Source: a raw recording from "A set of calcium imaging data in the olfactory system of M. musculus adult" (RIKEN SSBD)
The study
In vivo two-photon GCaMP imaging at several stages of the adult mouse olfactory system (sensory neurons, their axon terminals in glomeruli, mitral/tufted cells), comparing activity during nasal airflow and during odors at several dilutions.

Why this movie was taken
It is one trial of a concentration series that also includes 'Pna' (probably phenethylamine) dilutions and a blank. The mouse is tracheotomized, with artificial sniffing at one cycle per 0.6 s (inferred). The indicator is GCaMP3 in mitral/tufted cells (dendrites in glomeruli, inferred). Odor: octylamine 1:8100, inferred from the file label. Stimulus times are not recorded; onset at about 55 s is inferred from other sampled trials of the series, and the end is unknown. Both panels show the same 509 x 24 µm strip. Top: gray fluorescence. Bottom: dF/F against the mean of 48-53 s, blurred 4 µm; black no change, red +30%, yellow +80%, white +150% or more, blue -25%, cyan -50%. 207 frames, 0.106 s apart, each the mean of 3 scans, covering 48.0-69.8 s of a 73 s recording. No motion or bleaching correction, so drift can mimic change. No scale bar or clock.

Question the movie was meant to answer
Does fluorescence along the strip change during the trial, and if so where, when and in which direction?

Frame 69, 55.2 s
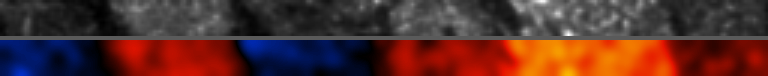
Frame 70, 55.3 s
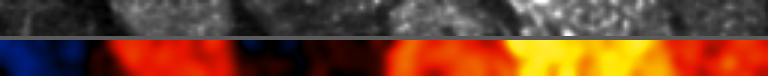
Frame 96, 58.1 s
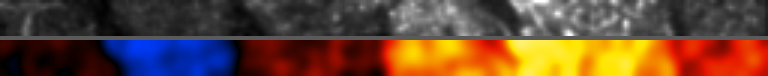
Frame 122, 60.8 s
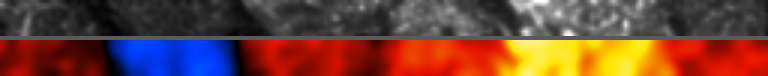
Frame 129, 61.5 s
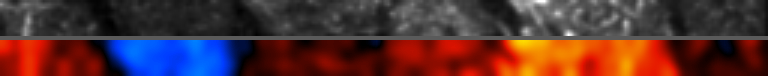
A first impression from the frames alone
One glomerulus is briefly excited, then suppressed with near loss of its airflow rhythm, then rebounds. Seen: the tuft rises with the first odor cycle to about +34% at 55.7 s and crosses its mean near 56.1-56.7 s. It then stays 15-25% below its mean for most of 58-61 s with less than half its earlier ripple, and recovers to peaks higher than before odor by about 67 s. The change follows its borders while neighbours brighten, and its dendritic texture nearly vanishes in place. Known: periglomerular inhibition of sensory terminals, lateral inhibition and receptor antagonism by odorants can all lower mitral/tufted output. Inference: one short burst followed by loss of both tone and rhythm suggests that sensory drive is gated off, perhaps by delayed presynaptic inhibition or by octylamine blocking a receptor that also carries airflow-driven activity.

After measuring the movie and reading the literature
Odor briefly excites, then quiets one glomerulus
In one trial from one mouse, an odor made one cluster of smell-relay dendrites brighten for one to two seconds, then go dim with a weaker air-driven rhythm for about six seconds and later overshoot; the cause of the dimming was not tested.

The tests that would identify the cause could not be run: no second octylamine trial, no sensory-axon or glutamate signal, no drug and no stimulus trace. What follows is one event in one mouse.

During octylamine 1:8100 the mitral/tufted dendrites of one glomerulus brighten to +30% and +35% in the first two sniff cycles, fall below their earlier mean by 56.9 s, and average -22% from 58 to 62 s. Their 0.6 s ripple falls to 36% of its earlier size. They reach -33% at 62.2 s, cross zero at 64.2 s and overshoot by 9%. All 12 sub-blocks of the tuft show all four phases. The blank tuft stays within -2.6 to +2.0% in every 4-s window.

Could processing have made it? The movie averages 3 scans per frame, blurs by 4 µm and shows a narrow excerpt. A 0.106 s frame resolves a 0.6 s cycle, neighbours keep their ripple in the same frames, shifts are at most 0.2 pixel and no frames repeat. Averaging and blur therefore do not explain it. The unsubtracted offset does make depth uncertain, and absolute ripple-to-tone proportion with it. The excerpt ends at 69.8 s, so full recovery is unseen.

Several measurements narrow the story. The texture persists in place (r = 0.96). The burst is absent in 3 of 3 'Pna' movies, where the same tuft shows milder suppression and rebound. In Pna 1:100 it recovers at 58.7 s, before the inferred odor end, so suppression does not simply last as long as odor. Seven of ten dimmed tuft-trials lose more than half their ripple; this tuft under weaker Pna, in 2 trials, does not, nor does one blank tuft-trial. A bright tuft under octylamine also loses ripple. The blank itself is not inert in other glomeruli.

The cause is open. Dual imaging found suppressed mitral/tufted calcium nearly always with reduced glutamate, favouring input loss. Suppression elsewhere survived GABA-B block but not glutamate-receptor block, which counts against delayed presynaptic inhibition without excluding it. The imaged neighbours fit poorly as sole source, since the trough deepens as two decline and the tuft recovers while a third stays bright. Receptor antagonism, adaptation and unimaged inhibition remain.

The nearest opened paper, PMC8059884, already reports biphasic responses in 26 of 748 glomerulus-odor pairs. What is left is one new example with an airflow ripple that shrinks. The likely source paper was not readable; its file label suggests that the trial belongs to Figure 6/S6.

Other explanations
1. Delayed GABA-B presynaptic inhibition (first reader): about 10%. Against: M/T suppression persisted under GABA-B block, which changed gain, not inhalation-linked dynamics (PMC8578712); other odors, so not excluded. Test needed and not possible here: GABA-B block.
2. Receptor antagonism/inverse agonism or sensory-neuron adaptation: about 40% together. For: tone and ripple fall together; PMC8059884 names OSN adaptation as a source of slow dynamics. Against: pure antagonism does not predict the burst; adaptation alone does not predict overshoot or burst-free Pna suppression. Test needed: axon imaging; not available.
3. Interglomerular/postsynaptic inhibition: about 40%. For: excited neighbours; M/T suppression abolished by APV+NBQX. Against imaged neighbours as sole source: the trough deepens to -31% at 62.1 s as g4 and g6 fall to +13 and +10%, and the tuft recovers while g5 stays at about +57%. Slow inhibition or unimaged glomeruli remain possible.
4. Ripple loss as indicator readout at low calcium: partial contributor, not measured. Against a purely proportional readout: lock-in ripple/mean is 0.58 of before. For it: with an unknown calcium-independent floor the two could be proportional; fitted floors disagree between trials, and the octylamine fit gives about -0.07.
5. Motion, bleaching, splice: under 3%. Scattered light from bright neighbours could add some ripple or brightness to the tuft, but cannot darken it.
6. Valve/pressure: under 5% for this tuft. The blank is not inert: g1 transients at about 55.7 and 61.7 s, and rises in g3-g6 (gray 1.13-1.38 of before), but this tuft stays at 1.03.

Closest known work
NEAREST OPENED: PMC8059884 (passages read). Same: excitatory, suppressive and biphasic responses at M/T dendrites over repeated inhalations in mouse glomeruli; biphasic in 26 of 748 glomerulus-odor pairs (glutamate sensor); suppressed calcium nearly always with suppressed glutamate. Left as new: only a description of one octylamine/Pna case in which a pre-odor airflow ripple shrinks with the suppression; not seen in the passages read, and the source paper itself was not readable.
PMC8578712 (opened, passages): M/T tuft suppression survives GABA-B block, lost with APV+NBQX; differs by pharmacology and odors.
PMC11908152 (opened, passages): concentration-dependent excitation and suppression in M/T glomeruli, explained by inhibition; awake, not rhythm.
PMC6597857 (opened, passages): inhalation-linked suppression under artificial inhalation, also with clean air; sparse.
PMC7335155 (opened, passages): antagonism in sensory axons and somata with mixtures; cites Inagaki et al. on inhibition in sensory neurons in vivo (not opened).
PMC13116878 (opened, passages): airflow responses cited in about 50% of sensory and 80% of mitral glomeruli; no biphasic odor response in passages read.
PMC4585128 (not opened; search opening only): habituation reflects reduced peripheral input.

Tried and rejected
- Drift, bleaching, splice as cause: rejected. First registration run failed on an argument.
- 'Texture nearly vanishes' and 'first cycle only': rejected.
- 'Suppression always carries rhythm loss': narrowed. Ten of 30 tuft-trials have a 58-61.9 s gray mean below every pre-odor 4-s window. Ripple falls below half in 7 of 10 (this tuft in octylamine; g3 and g6 in 3 of 3 Pna each). It does not in 3: this tuft in Pna 1:300 and 1:900 (0.79 both) and g1 in the blank (1.01).
- 'Rhythm loss needs suppression': rejected; g4 in octylamine is bright (1.70) with ripple 0.57.
- 'Released at odor end' as a general rule: not kept; Pna 1:100 recovered at 58.7 s.
- Pna ripple loss in this tuft: brief, lowest 1.8-s windows 0.46, 0.60, 0.73 of before.
- Phase shift of the residual ripple (about -55 deg): not claimed; small ripple, 64 deg frame step, similar shift in g5.
- Single calcium-independent floor: fits disagree.

